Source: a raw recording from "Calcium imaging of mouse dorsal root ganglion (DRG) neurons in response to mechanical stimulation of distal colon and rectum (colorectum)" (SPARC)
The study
The authors record sensory neurons in thoracolumbar and lumbosacral DRGs (T12 to S1), still connected ex vivo to the colorectum, to find which respond to mechanical stimuli (distension, mucosal shearing) and chemical stimuli, and where they lie.

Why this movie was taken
It is one of many routine recordings, not chosen for its content; it may be uneventful. It shows the L1 DRG of a female mouse, 29.9 weeks, saline group. VGLUT2 neurons express GCaMP6f (brighter when calcium rises); only a small share of a ganglion's neurons serve the colon. The stimulus, read from the file name, is probably graded distension (15 to 60 mmHg steps); onset times are not recorded. 'Lyr1' may mean a focal layer. Top: widefield fluorescence, reduced in size. Bottom: same field, aligned, rise over baseline relative to surroundings (black none, white 4%), lightly smoothed; it hides field-wide changes, and movement, focus shifts, debris or dust can light it up. 175 frames, one in 12 of 2100, so brief events can be missed. No time stamps (complete recordings in this series last about 30 to 35 s); scale unknown.

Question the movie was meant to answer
Do any neurons in this ganglion change their calcium signal during the recording, and if so where and when?

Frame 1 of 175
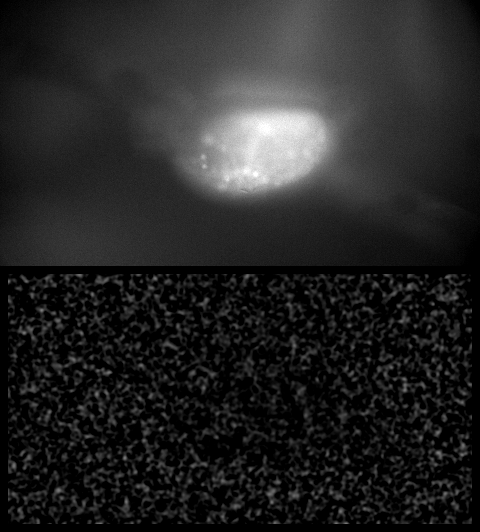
The L1 dorsal root ganglion holds the cell bodies of sensory neurons, each normally wrapped in satellite glia and sending one axon that splits toward the periphery and the spinal cord. A small share of these neurons reach the distal colon and rectum, at this level mainly through the splanchnic nerves. When the gut wall stretches, mechanosensitive endings depolarise and fire. Spikes travelling toward the cord also invade the soma, where voltage-gated channels admit calcium and GCaMP6f in the VGLUT2 neurons brightens. Graded distension, the probable stimulus, should recruit low-threshold afferents first and high-threshold, possibly nociceptive ones at higher pressures.

For now the ganglion appears to be at baseline. Its packed neurons merge into one glowing oval, and only a few somata stand out, mostly along one long margin and near one end, probably because they lie in focus or express more sensor. Their steady brightness alone cannot show firing: high expression, raised resting calcium or an injured cell would look the same. The rise map carries only fine noise across tissue and surroundings, weaker over the bright ganglion where relative noise is lower, and no soma-sized spot emerges. No neuron is detectably responding yet, though a rise shared by the whole ganglion could be hidden.

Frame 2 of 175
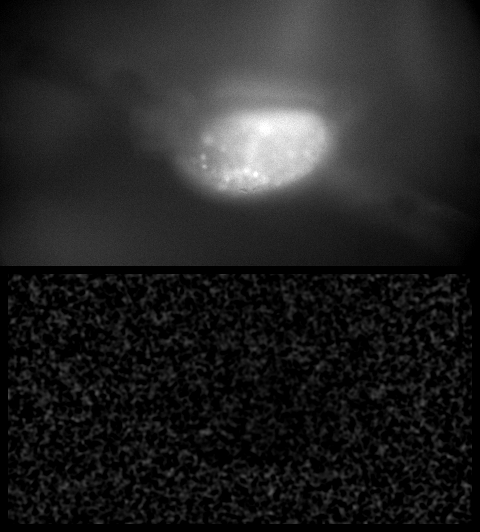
The ganglion's neurons stay at rest over this interval of roughly 0.2 s, judging by the usual length of these recordings. The somata that stand out along the margin and near one end keep the same places and brightness, and no soma-sized rise emerges in the map. The fine speckle has dimmed everywhere, including outside the ganglion where there are no cell bodies, so it reflects noise rather than a fall in neuronal calcium.

A burst of spikes in a well-focused colonic afferent would probably have shown by now. In lumbosacral ganglia prepared the same way, even one spike usually brightens the soma by more than 3% and fades within 1 to 2 s (PMC6513768). Weak firing could still go unseen in a soma that lies deeper, because glow from out-of-focus neighbours dilutes its signal. The quiet fits afferents not yet driven by distension, or a ganglion with few colonic neurons in focus; the frames cannot separate these.

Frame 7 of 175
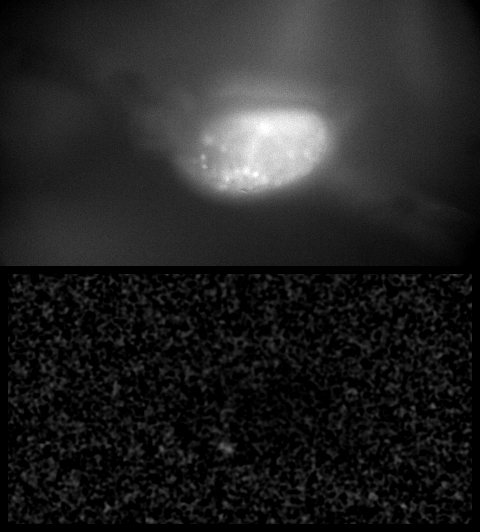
A neuron, or a few neighbours, among the somata crowded along the ganglion's long margin begins to take up calcium. A compact patch of rise appears there faintly one frame before this one and is clearer now, about 0.2 s later. It climbs from nothing to nearly 2% above the surrounding tissue in about half a second, although no single soma stands out as brighter by eye. Spikes invading the soma and opening voltage-gated calcium channels would produce a fast onset like this, and out-of-focus glow from neighbours would keep it small.

Tissue movement is a weak alternative, because the ganglion holds its position to within about 1 to 2% of a soma's width while the patch appears, and the equally sharp-edged somata beside it do not change. A thin streak near the small somata at one end came and went within about a frame earlier, which looks more like noise than a calcium transient. The frames cannot yet distinguish a distension response from spontaneous activity. The rest of the ganglion shows no response.

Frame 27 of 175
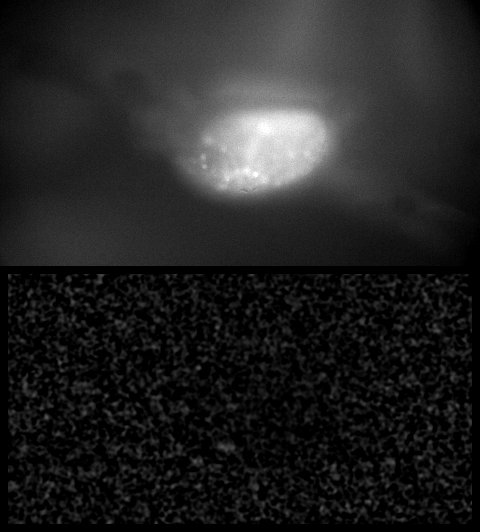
The neuron, or tight group, along the long margin keeps its calcium raised for more than 3 s and is now starting to clear it. The rise holds at about 1.5 to 2% over its surroundings, with a slight dip partway, and turns down only in the last half-second of this interval. The ganglion does not move during this time and the bright, sharp-edged somata beside the site do not light up with it, so calcium entry is much more likely than displacement.

In similar preparations the signal left by one spike fades within 1 to 2 s (PMC6513768), so a plateau this long needs repeated spikes arriving faster than pumps and mitochondria can remove the calcium. The patch is two to three times wider than an in-focus soma, so it probably comes from a soma lying deeper and blurred, or from neighbours firing together; either would also explain why it stays so faint. The trigger is unknown: the start of a distension step or spontaneous firing would look alike. The rest of the ganglion shows no detectable response, so any recruitment is very sparse.

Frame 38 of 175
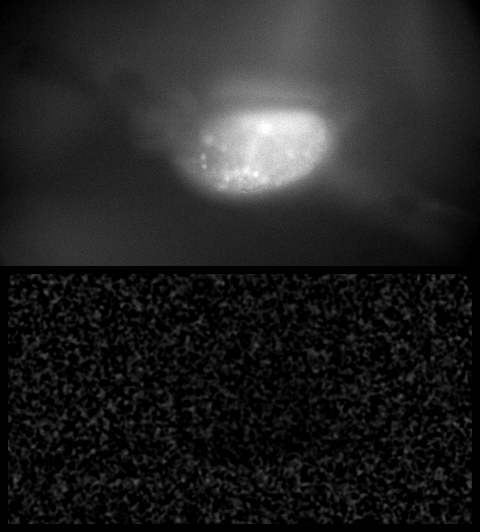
The neuron, or tight group, along the long margin clears its calcium and comes back close to rest. Its rise falls smoothly through this interval rather than stopping at once, losing about two thirds of its height in roughly 2 s, and by now only a trace remains. Once spikes stop reaching the soma, calcium is pumped out or taken into stores and GCaMP6f releases the rest; in similar ganglia that takes 1 to 2 s (PMC6513768), so the slope suits a burst that has ended.

The ganglion stays still and the in-focus somata keep their sharpness, so neither displacement nor a focus change explains the fall. The lack of a second rise argues against continued strong firing there, but weak firing could go undetected. No other neuron shows a soma-sized rise, so nothing here points to recruitment by a distension step.

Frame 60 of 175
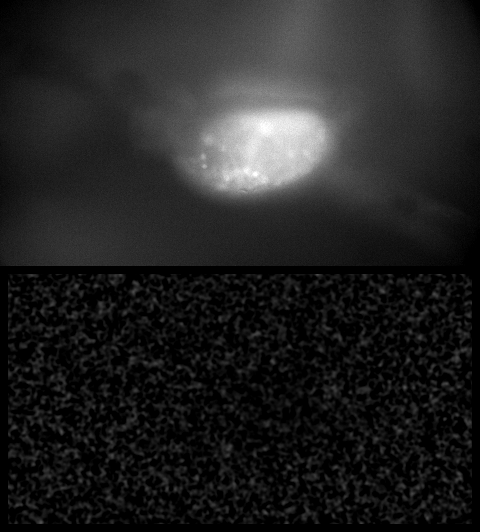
The neuron, or tight group, along the long margin takes up calcium again. A rise returns at the same place about 1.5 to 2 s into this interval, peaks briefly at 1 to 2% some half a second later, drops back by more than half within about 0.6 s, and now hovers at about 0.5 to 1%. No soma visibly brightens in the widefield view. A short burst followed by slower firing would fit: each group of spikes lets in a little calcium before pumps and stores remove it.

The whole ganglion also slides by about 4% of a soma's width near the start of this interval and stays there, which may be the gut being inflated: in a lumbosacral recording of this series, such held displacements come with strong distension responses. The calcium peak does not follow that shape, arriving one to two seconds after the slide and falling while the tissue stays put, so movement is unlikely to have made it. It could be a delayed response to gentle distension, or another bout of spontaneous firing. The other neurons show no response, so any activity remains confined to this site.

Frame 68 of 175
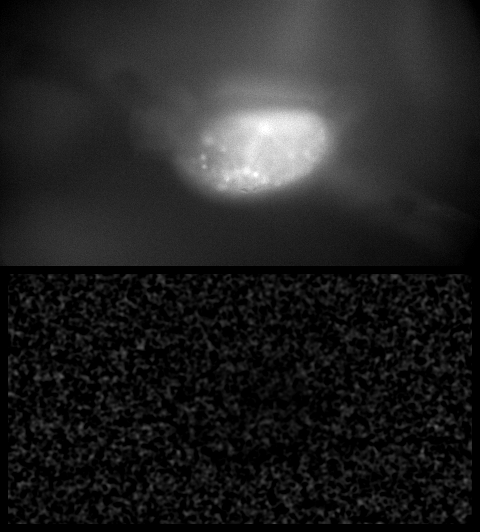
The neuron, or tight group, along the long margin takes up a little more calcium and then begins to return to rest. The rise strengthens again at the same site, reaches about 1.2% within the first 0.2 to 0.8 s of this interval, and is sinking into noise by the end. Further spikes reaching the soma before pumps and stores had cleared the earlier calcium would produce such a flare.

At its clearest the patch looks double, which could mean two neighbouring somata, though noise could split it too. Just after the flare begins the ganglion slides back to where it lay before, and the calcium signal fades within a second or so of that return. If the small displacement marks gentle inflation of the gut, this second episode ran through most of that step and stopped with it, which would suit a stretch-driven afferent; an unrelated bout of firing that happened to end then remains possible. No other neuron detectably responds, so no wider population is recruited here.

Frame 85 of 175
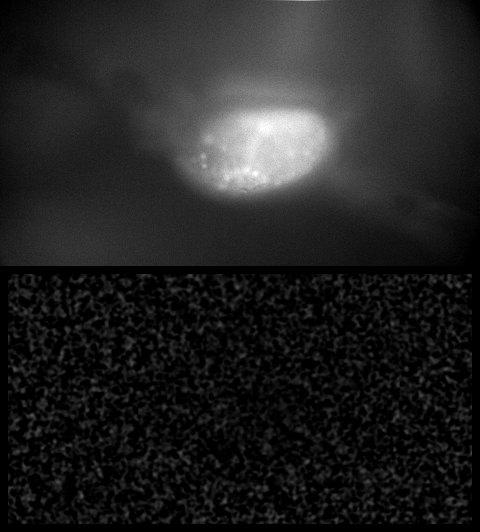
The neuron, or tight group, along the long margin settles back to rest over the first one to two seconds of this interval of roughly 3 s, and no other soma lights up in a way that lasts from one moment to the next. Spikes have probably stopped reaching it, or are too few to admit detectable calcium. Its activity still looks like separate bouts rather than one sustained discharge.

Meanwhile the ganglion slides again, by about a tenth of a soma's width, within the first second, and holds that position to the end. This is larger than the earlier slide and just as flat-topped, so it probably marks a stronger inflation of the attached gut, although a mechanical shift of the preparation could look similar. No calcium rise comes with it at the active site. That makes displacement a poor explanation for the earlier rises, and it argues against a low-threshold stretch afferent, which should fire more at higher pressure. Colonic afferents deeper in the ganglion could still fire unseen beneath the out-of-focus glow.

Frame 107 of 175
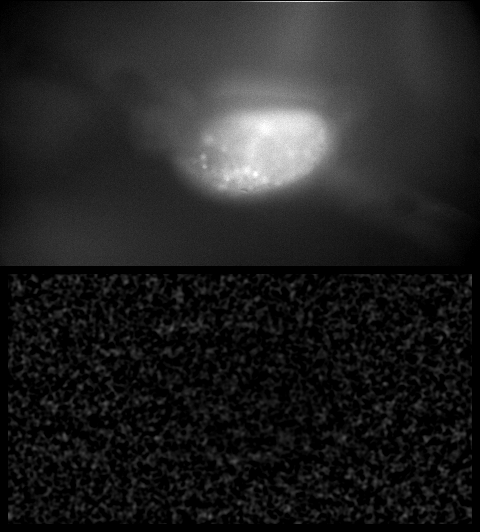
The ganglion's neurons remain at rest through these roughly 4 s. The active site on the long margin stays at baseline to within about 0.2 to 0.4%, so either its firing has stopped or its spikes are too sparse to lift somatic calcium.

The ganglion is released from its displaced position about midway, rests there for a little over a second, and is then displaced again, further than before, by the current frame. A hold, a short release and a stronger hold are what successive distension steps pulling on the ganglion through the attached gut would produce; simple drift would not go back and forth. Faint horizontal streaks appear in the rise map with the new shift, both along the margin and beyond the ganglion where no somata lie, so I would not read them as calcium entry. If these are pressure steps, they recruit no detectable neurons at this focal level. One small soma near the far end has crept up by about 1% since the start, without any sudden rise, then dips as the tissue shifts, so a slow change in how it lies in the focal plane explains it as well as calcium does.

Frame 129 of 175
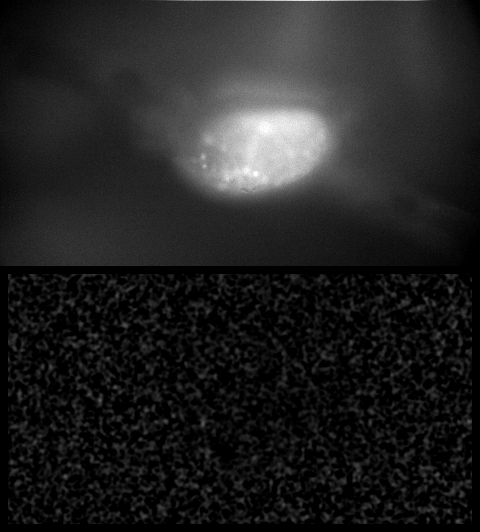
The ganglion's neurons show no convincing calcium response over these roughly 4 s, although the tissue stays displaced for nearly all of them. Faint rises along the long margin stretch into thin arcs that follow the ganglion's edge rather than filling one soma, and they vanish as the ganglion slides back just before the current frame. An edge held slightly out of register explains arcs that last as long as the displacement; the probable cause is a distension step transmitted through the gut.

The site that fired earlier stays flat throughout, even though the displacement is several times larger than during its second bout. That strengthens the case that its earlier, compact rises were neuronal. A weak speck over the upper of the paired small somata near the far end becomes visible as the tissue returns. This cell has been brightening slowly since early in the recording, by about 2% in all, with no abrupt onset, which suits gradual drift in depth or a slow calcium rise better than a burst of spikes. No distension-driven recruitment is detectable.

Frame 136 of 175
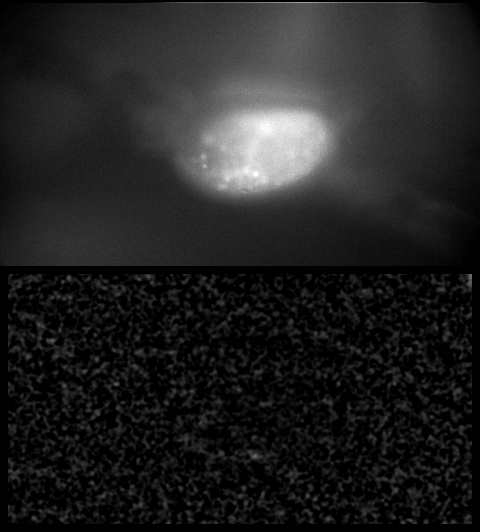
The ganglion lies close to its original position for about a second and no neuron shows a new calcium transient. The upper of the paired small somata near the far end stays about 2% above its level early in the recording, and its speck flickers only because that small, slow gain sits at the edge of the noise. Raised calcium from sparse firing could do this, but a single spike in a well-focused soma would be expected to give a sharp step and a decay within 1 to 2 s (PMC6513768), and none appears.

At the end the ganglion is abruptly displaced again, probably by another pressure step acting through the gut, and the speck is lost with it. A new faint patch on the long margin appears over the dark mark, likely dust or debris, rather than over a soma, and thin streaks accompany it. I would read these as displacement, not a third bout of firing. No distension-driven recruitment is detectable.

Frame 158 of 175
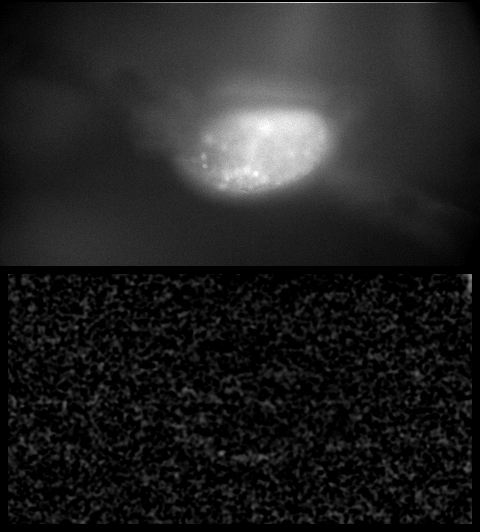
The ganglion is held out of place through these roughly 4 s, further than in any earlier shift, and its neurons show no convincing calcium response. A faint arc of rise spreads along the long margin within the first second and persists. It runs past many somata and along edge where none stands out, and short crescents appear inside the ganglion too, probably dust now out of register with the tissue. Colonic afferents are few and would light up as separate cell-sized spots, so a displaced edge explains the arc better than many neighbours firing together.

A small speck within the arc, over one soma near the end of the marginal row, comes and goes with it. The same spot brightened weakly during the previous held displacement, so it probably marks that cell's edge moving. If this is the strongest distension step, as the size of the pull suggests, high-threshold afferents should be firing now, and none is detectable in focus, including at the site that fired earlier. Movement of this size could still mask weak firing along the margin.

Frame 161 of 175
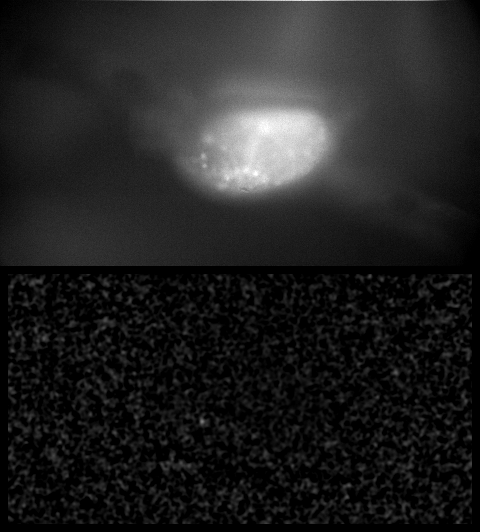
The ganglion is released from its displaced position, and the signals that came with the displacement go with it. Over about 0.6 s the arc along the long margin and its speck at the end of the marginal row fade into noise as the field's edge jumps back. If the displacement marks a distension step, this is the gut being let down, and no neuron brightens or dims in the way an afferent switching off would.

Over the same time the upper of the paired small somata near the far end stands out again, at perhaps 1 to 1.5%. This is not a fresh transient: the cell was already brighter than early in the recording and was hidden while the tissue was out of register, as happened when the previous displacement ended. Slowly raised calcium or slow drift in depth could both underlie it. No other neuron detectably responds, so there is still no sign of distension recruiting a population.

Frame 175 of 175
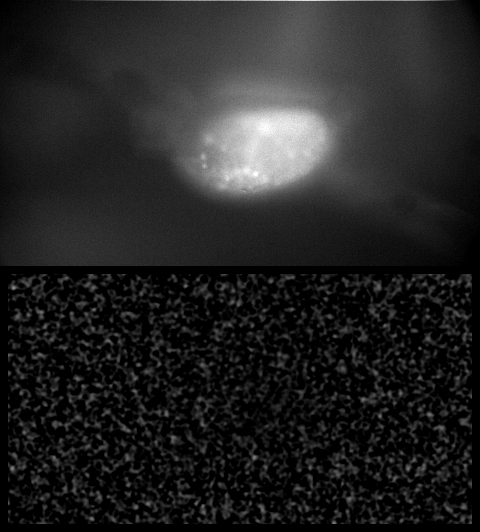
The upper of the paired small somata near the far end stays raised for about 2 s, at its highest level of the recording, about 2 to 2.5% above where it began. It shows no clear onset, peak or decay, only the continuation of a slow climb, and a bright soma on the long margin has drifted up by about 1% in the same gradual way. Slow settling of the tissue in depth therefore explains it at least as well as calcium held up by sparse spikes. Noise increases across the whole field in the final frame, including outside the ganglion, so the loss of the speck there cannot be read as calcium clearance.

Over the recording, the best evidence for firing is the pair of compact episodes along the long margin. They began while the ganglion was still, or barely displaced, and the site stayed silent through the three larger displacements, so neither movement nor strong distension explains them well. No population response to distension is detectable. Most neurons in focus probably do not serve the colon or were not driven; weak or deep activity could be hidden.

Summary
Sensory neurons in this ganglion carry signals from the periphery to the spinal cord. When an ending fires, spikes also invade the soma, calcium enters through voltage-gated channels, and GCaMP6f brightens until pumps and stores clear it. Distension should do this in the few neurons that serve the colon.

Here most neurons in focus showed no detectable change. Times assume a recording of 30 to 35 s. One site on the long margin, a soma slightly out of focus or a tight group, took up calcium twice. The first rise began at about 1 s, reached nearly 2% within half a second, held for over 3 s and decayed over roughly 2 s. The second came at about 8.5 to 9.5 s as a brief peak, then a slower flare that ended by about 12 to 13 s. Trains of spikes fit both. The ganglion itself was displaced and released four times, each hold lasting 4 to 5 s and the pull generally growing, probably the four distension steps transmitted by the gut. The site was silent during the last three. Arcs along the margin came and went with the last two holds and reflect displacement. A small soma near the far end brightened slowly, by 2 to 2.5% in all, more like drift than firing. No population response appeared.

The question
Yes, probably one neuron, or a few neighbours, on the long margin: frames 6 to about 40 (plateau to frame 24, then decay) and about 48 to 68 (peak near 51, flare at 61 to 66). Both are small and no single soma visibly brightens in the widefield view, but their onsets do not match tissue movement. The small soma near the far end is doubtful. The marginal arcs and patches in frames 104 to 127 and 136 to 160 are probably displacement.

Stimulus onsets are not recorded, but the ganglion was held displaced in frames 40 to 62, 71 to 95, 103 to 127 and 136 to 160. The lumbosacral recording checked from this series shows similar displacement steps with strong neuronal responses, two other recordings of this ganglion show comparable shifts, and the published protocol used four 5 s steps (PMC6513768). On that reading the first rise preceded any distension, the second fell mostly within the gentlest step, and no neuron in focus followed the stronger ones. Sampling one frame in 12, out-of-focus glow and movement could hide weak responses.

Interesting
1. The marginal site fired before the first presumed step and not during the strong ones. Low-threshold muscular afferents answer all four pressures and high-threshold ones the higher pressures (PMC6513768), so this is more likely ongoing activity of a neuron that may not serve the colon, or a fast-adapting one. I am fairly confident it is neuronal, and unsure of its target. Traces from all 2100 frames against the pressure record, an unstimulated recording, and tracer injected into the colon would test it. The same place was quiet in two recordings at other focal layers, which fits irregular firing or a soma out of their focus.

2. The ganglion's movement may itself record the stimulus. Its four held shifts are regular and roughly graded, as in the lumbosacral recording. I am fairly sure of the movement and moderately sure that distension causes it. The pressure record would settle this; distending a gut whose nerves are left attached but silenced would show whether the pull alone makes the marginal arcs.

3. A few small somata stay bright throughout. They may express more sensor, hold raised resting calcium, be injured or just lie in focus. I am unsure which. Focal stacks, a ratiometric calcium dye and later staining for injury and subtype markers could tell.

